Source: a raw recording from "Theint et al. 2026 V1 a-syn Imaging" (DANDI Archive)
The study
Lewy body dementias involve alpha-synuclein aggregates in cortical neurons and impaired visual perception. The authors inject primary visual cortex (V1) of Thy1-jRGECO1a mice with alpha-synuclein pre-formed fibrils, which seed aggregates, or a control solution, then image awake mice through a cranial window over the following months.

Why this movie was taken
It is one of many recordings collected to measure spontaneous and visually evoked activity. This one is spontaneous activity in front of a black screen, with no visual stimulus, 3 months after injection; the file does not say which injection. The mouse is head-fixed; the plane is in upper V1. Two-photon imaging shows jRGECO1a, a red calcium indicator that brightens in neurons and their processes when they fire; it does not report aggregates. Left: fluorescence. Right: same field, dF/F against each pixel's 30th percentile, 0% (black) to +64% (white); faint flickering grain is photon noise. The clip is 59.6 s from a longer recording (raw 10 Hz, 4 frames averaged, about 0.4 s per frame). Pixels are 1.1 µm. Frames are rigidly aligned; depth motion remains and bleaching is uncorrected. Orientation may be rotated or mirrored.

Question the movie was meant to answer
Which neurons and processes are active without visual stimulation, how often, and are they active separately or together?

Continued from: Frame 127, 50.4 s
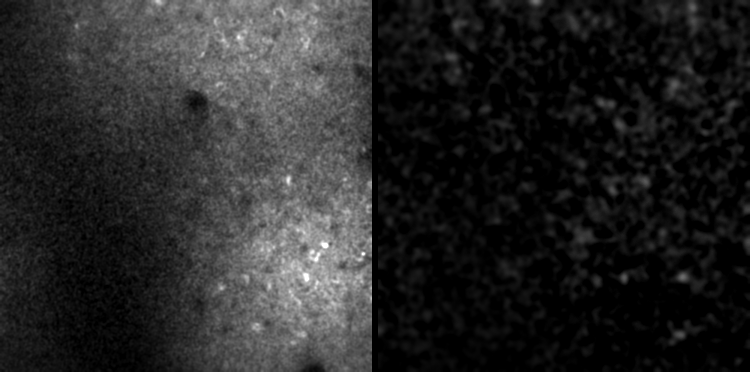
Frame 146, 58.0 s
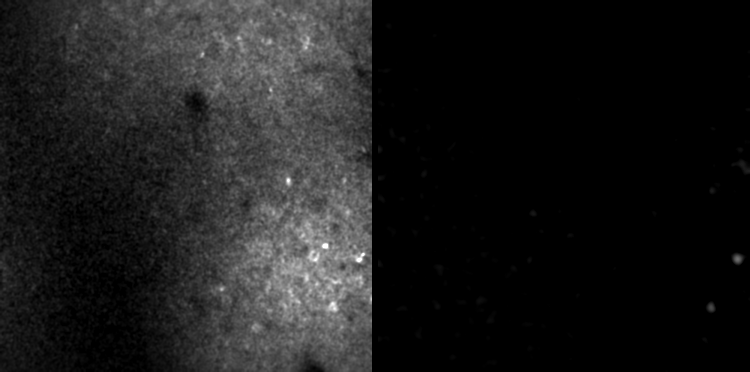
V1 builds from sparse firing to a sustained local event while the tissue itself moves, then dims deeply. The lower-border cell reaches the top of the dF/F scale at 51.2 s and holds there to 53.2 s, so it must be firing repeatedly. A neighbour above it climbs from 51.2 s to its own peak at 53.2 s, an upper-field cell is bright at 51.2-52.0 s and a cell at the cluster's upper edge at 52.8 s. Neuropil lifts even in the dim flank.

Shared drive may have recruited them, but here the fine structure of both regions changes from 51.2 to 54.0 s and is smeared at 53.6 s, so the brain shifted, perhaps as the mouse moved. Several spots may only have come into view. The lower-border cell is the safest example of firing, because it was active in the same place before the shift. It weakens after 53.6 s and is gone by 55.6 s.

From 55.6 s the field darkens, to 14-17 % below its quiet level at 56.4 s, rebounds at 57.2 s with a few active structures and sinks again at 58.0 s. This may hide weak activity. At 58.0 s two far-edge structures stand out. One has stayed raised since about 55.2 s; the other is new and lies where a cell fired at 39.6 s.

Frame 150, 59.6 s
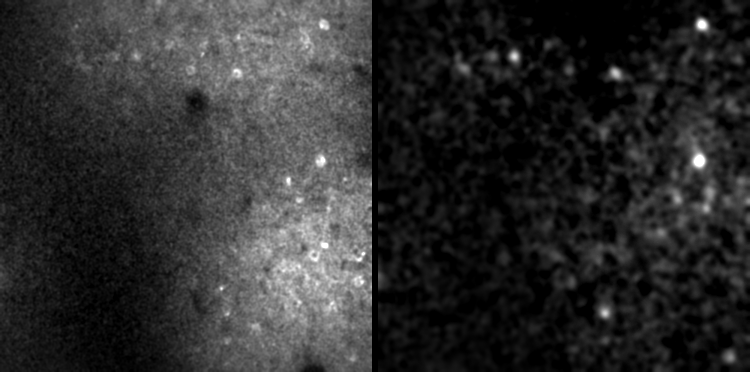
V1 leaves near-silence abruptly, ending the clip with another shared rise and a few strongly active cells. The two far-edge structures weaken at 58.4 s and are at or near baseline by 58.8 s, as their firing wanes. A cluster structure stands out weakly at 58.8 s. Then, within 0.4 s, about ten structures become active. The cell that outlasted the 4.4 s burst is one of them: the same rimmed body, undetectable a frame earlier, reaches the top of the dF/F scale, as does another at the upper far corner. An upper cell that was active at 16.0 and 27.2 s joins them, with others in the upper field and near the lower border, as neuropil lifts, even in the dim flank.

Shared drive probably recruited this subset, which again includes a repeatedly active neuron. The cluster's landmarks hold steady, while outlines in the upper field change together, so slight movement may contribute there. Resting-bright cluster cells show little dF/F, and neuropil along part of the upper edge stays dark, so the rise is uneven. This recovery makes bleaching an unlikely main cause of the silence from 55.6 s. With the clip ending here, neither duration nor clearance can be judged.

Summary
V1 pyramidal neurons receive recurrent, thalamic and neuromodulatory drive even without patterned vision. Firing admits calcium, which brightens jRGECO1a in somata, dendrites and axons. In this mouse line the signal halves in roughly 0.11-0.18 s [PMC6181368], so one-frame disappearances are expected and signals lasting a second or more mean repeated firing.

Over the minute, V1 showed three kinds of activity. Single cells fired in staggered bouts, some sustained: an upper-edge cell at 8.8-12.8 s and a lower-border cell at 32.0-34.8 and 51.2-54.8 s. Many cells were active together at 4.4, 10.8, 37.6 and 59.6 s, about ten to twelve each time. The whole field, dim flank included, also rose and fell: lifts of about 8-12 % came at 4.4, 14.0, 16.0, 18.0, 22.0, 25.2, 29.2, 32.0 and 43.6 s, and troughs at 6.4, 13.2, 17.2, 28.4, 40.8, 56.4 and 58.0 s. The largest lift, at 32.0 s, recruited few cells, so diffuse signal and local firing are only loosely linked.

The tissue's fine structure stayed steady for most of the clip. The clear exception is 51.2-54.0 s, when the brain moved; outlines in the upper field also change at 59.6 s. No lasting trend in activity is established.

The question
The movie answers this partly. Activity is mostly separate and staggered, interrupted by events with several members. A few cells do much of it. The rimmed cell that outlasted the 4.4 s burst was active in about eleven bouts, from 2.0 to 59.6 s; a far-edge cell had about as many, the lower-border cell about seven and a cell beside the cluster six. Many other structures appear once or a few times.

There is no single fixed ensemble, but some partners recur. The outlasting cell and a cluster-side cell overlap near 2.0, 4.4, 6.0, 16.0 and 46.8 s, and the lower-border cell and the cell beside the cluster near 9.2, 26.0, 37.6 and 51.2 s, more than expected if their timing were independent. These pairs were picked from many, so the evidence is suggestive.

The dim flank has occasional events, but weak labelling or shadowing may hide others. The counts come from one minute and depend on the threshold, so they are not firing rates. Nothing here identifies the injection or shows an alpha-synuclein effect.

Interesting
1. Field-wide lifts spread almost evenly into the dim flank, and similar swings occur in three other recordings, two of them from other mice. They could be neuropil activity under shared arousal, or partly optical. Cells' contrast rises less than the background, which argues against simple whole-image brightening. I am confident of the pattern, not its cause. Pupil and running recordings, plus a calcium-insensitive label, would separate these.

2. Several bright spots keep low dF/F through quiet and shared events. They could be indicator-rich neurons, cells with high resting calcium, lipofuscin, or jRGECO1a trapped in lysosomes, which is bright and responds less [PMC4846379] and also occurs in Thy1-jRGECO1a mice [PMC6181368]. I am moderately sure of the pattern, less so of its meaning, since other cluster cells do respond (14.8 s). Histology with a lysosomal marker could distinguish these; alpha-synuclein staining would test any relation to aggregates.

3. The outlasting cell joins both multi-cell events (4.4, 59.6 s) and quieter moments (8.4, 18.4 s), but misses others, such as 14.0 and 37.6 s. It may be a highly excitable neuron or one with broad input. Its identity is secure, since the same rimmed body reappears; its role is a guess. Longer recordings with simultaneous arousal measures could test whether it follows the network or leads it.

